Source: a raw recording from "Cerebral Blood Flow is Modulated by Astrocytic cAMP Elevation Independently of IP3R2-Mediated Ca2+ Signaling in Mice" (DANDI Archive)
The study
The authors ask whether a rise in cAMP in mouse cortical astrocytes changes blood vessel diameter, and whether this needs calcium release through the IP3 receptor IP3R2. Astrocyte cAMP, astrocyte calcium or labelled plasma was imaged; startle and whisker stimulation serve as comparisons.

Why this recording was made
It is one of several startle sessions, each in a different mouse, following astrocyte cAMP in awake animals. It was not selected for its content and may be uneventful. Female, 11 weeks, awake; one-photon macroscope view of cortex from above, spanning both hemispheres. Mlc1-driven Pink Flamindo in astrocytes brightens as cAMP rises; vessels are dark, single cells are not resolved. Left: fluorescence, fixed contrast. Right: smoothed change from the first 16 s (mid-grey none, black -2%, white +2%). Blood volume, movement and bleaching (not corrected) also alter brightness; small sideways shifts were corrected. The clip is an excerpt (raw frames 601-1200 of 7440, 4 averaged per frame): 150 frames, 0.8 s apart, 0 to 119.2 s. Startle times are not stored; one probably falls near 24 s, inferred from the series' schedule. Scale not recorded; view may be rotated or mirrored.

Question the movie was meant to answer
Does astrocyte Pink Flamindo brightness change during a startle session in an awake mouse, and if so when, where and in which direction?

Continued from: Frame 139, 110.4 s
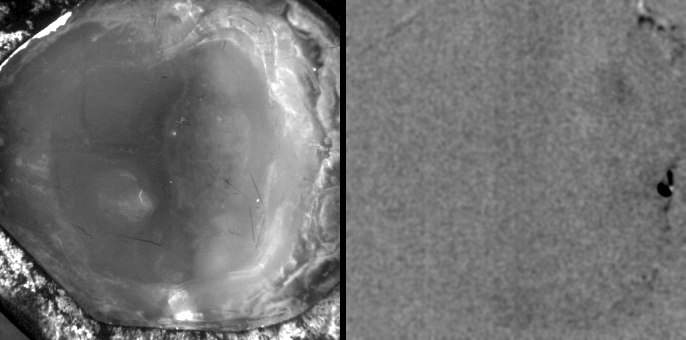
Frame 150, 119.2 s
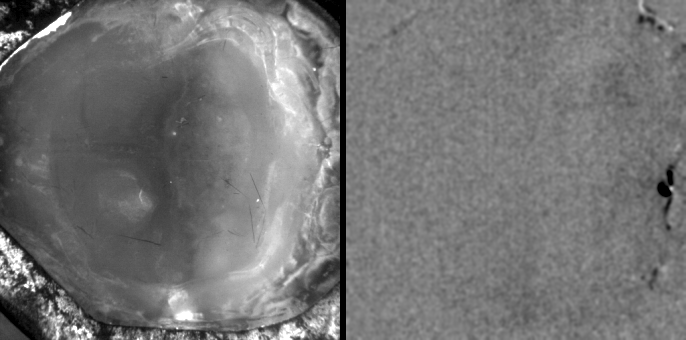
The astrocytes end the clip with their signal close to reference in both cortical hemispheres and in the tissue behind the sinuses, about 95 s after the jolt, and no delayed cAMP rise appears. A lift of about 0.1% near 116 to 117 s is shared by all these regions, so blood volume is a likelier cause than cAMP. The small dim patch at the rear edge of the window persists near 0.35% without clearly spreading, so local blood or tissue position remains a better guess than falling cAMP. Margin marks lengthen slightly by 119.2 s, suggesting a small movement, yet no strip returns over the venous sinuses.

Over the whole clip, the brief flashes over the sagittal and transverse sinuses were probably vascular or mechanical. The only candidate for glial cAMP was the weak glow behind the sinuses, probably over cerebellum and colliculi, which grew from about 30 s, peaked near 37 s and drained by about 97 s, but blood volume could explain it too. Cortex showed only a small, brief rise that followed the veins, so a widespread startle-driven cAMP rise was not shown, though bleaching or greater blood absorption could hide a small one.

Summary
Astrocytes balance cAMP synthesis by adenylyl cyclase, which noradrenaline can drive through β receptors, against breakdown by phosphodiesterases; Pink Flamindo reports the average over many cells, seen through blood. The signal stayed within about 0.15% until near 20 s, then dipped slightly. At 23.2 s the meeting point of the sagittal and transverse sinuses flashed to the map's +2% limit as the window margin shifted, fell to about 0.95% by 24.8 s, then rose to a second peak at 32 s and rebounded at 36.8 s. Weaker strips there at 52.8, 60.8 and 68.8 s each largely vanished within 1.6 s, and a faint one came at 76.8 s. These were probably veins losing and regaining blood, or tissue shifting during movement, because they follow the sinuses and astrocytes normally take longer to clear cAMP.

A broader, weaker glow grew behind the transverse sinuses, probably over cerebellum and colliculi on both sides of the midline. It began near 30 s, peaked at about 1.0% at 36.8 s, and declined with bumps to reference by about 97 s. It could include a small cAMP rise.

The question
Partly. Brightness does change, mostly upward. The largest changes follow the venous sinuses (23.2 and 29.6 to 36.8 s, briefly at 52.8, 60.8 and 68.8 s) and are probably not cAMP. Cortex of both hemispheres rises about 0.3 to 0.5% at 23.2 s and again around 32 to 37 s, in step with the veins, and is near reference by 44 s, so a cortical cAMP response is not shown. That agrees with facial air puffs raising astrocyte calcium but not significantly cAMP in mouse auditory cortex (PMC6981284). The better candidate is the glow behind the sinuses, beginning about 6 s after the jolt. Whether it is cAMP cannot be settled: blood volume is unmeasured, and bleaching could hide small rises. Startle times are not stored, but four other mice in this series show a sinus flash at 23.2 to 24 s, which supports a scheduled startle.

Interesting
1. The flashes form a sideways Y along the sagittal and transverse sinuses, in this mouse and the four others. Movement may drive blood out of these veins; haemoglobin falls early in a large vein of the sagittal sinus at locomotion onset (PMC11931294). I am fairly confident of a non-cAMP source, less of its mechanism. Filming behaviour while imaging labelled plasma and a cAMP-insensitive fluorophore would test this.

2. The glow outlasts the venous strips, and a slow brightening behind the sinuses also follows the flash in the four other mice. It could be cAMP in cerebellar or collicular glia, or a regional fall in blood volume. Its short-term bumps closely match those of cortex, so part of it is shared, probably blood or movement; activity-independent GFP can itself change by about 1% at locomotion onset (PMC12119086). Confidence in cAMP is low. Haemoglobin reflectance imaging, a cAMP-insensitive sensor mutant and a β-receptor blocker could separate these.

3. The last four strips peaked 8 s apart, the first three of them with the same margin mark, and cortex and glow sank after each and recovered before the next. Repeated movement followed by a rise in tissue blood volume could produce this. Confidence is low to moderate: the series is short and lapsed after 76.8 s. Longer recordings with logged startles, pupil, breathing and locomotion could test it.

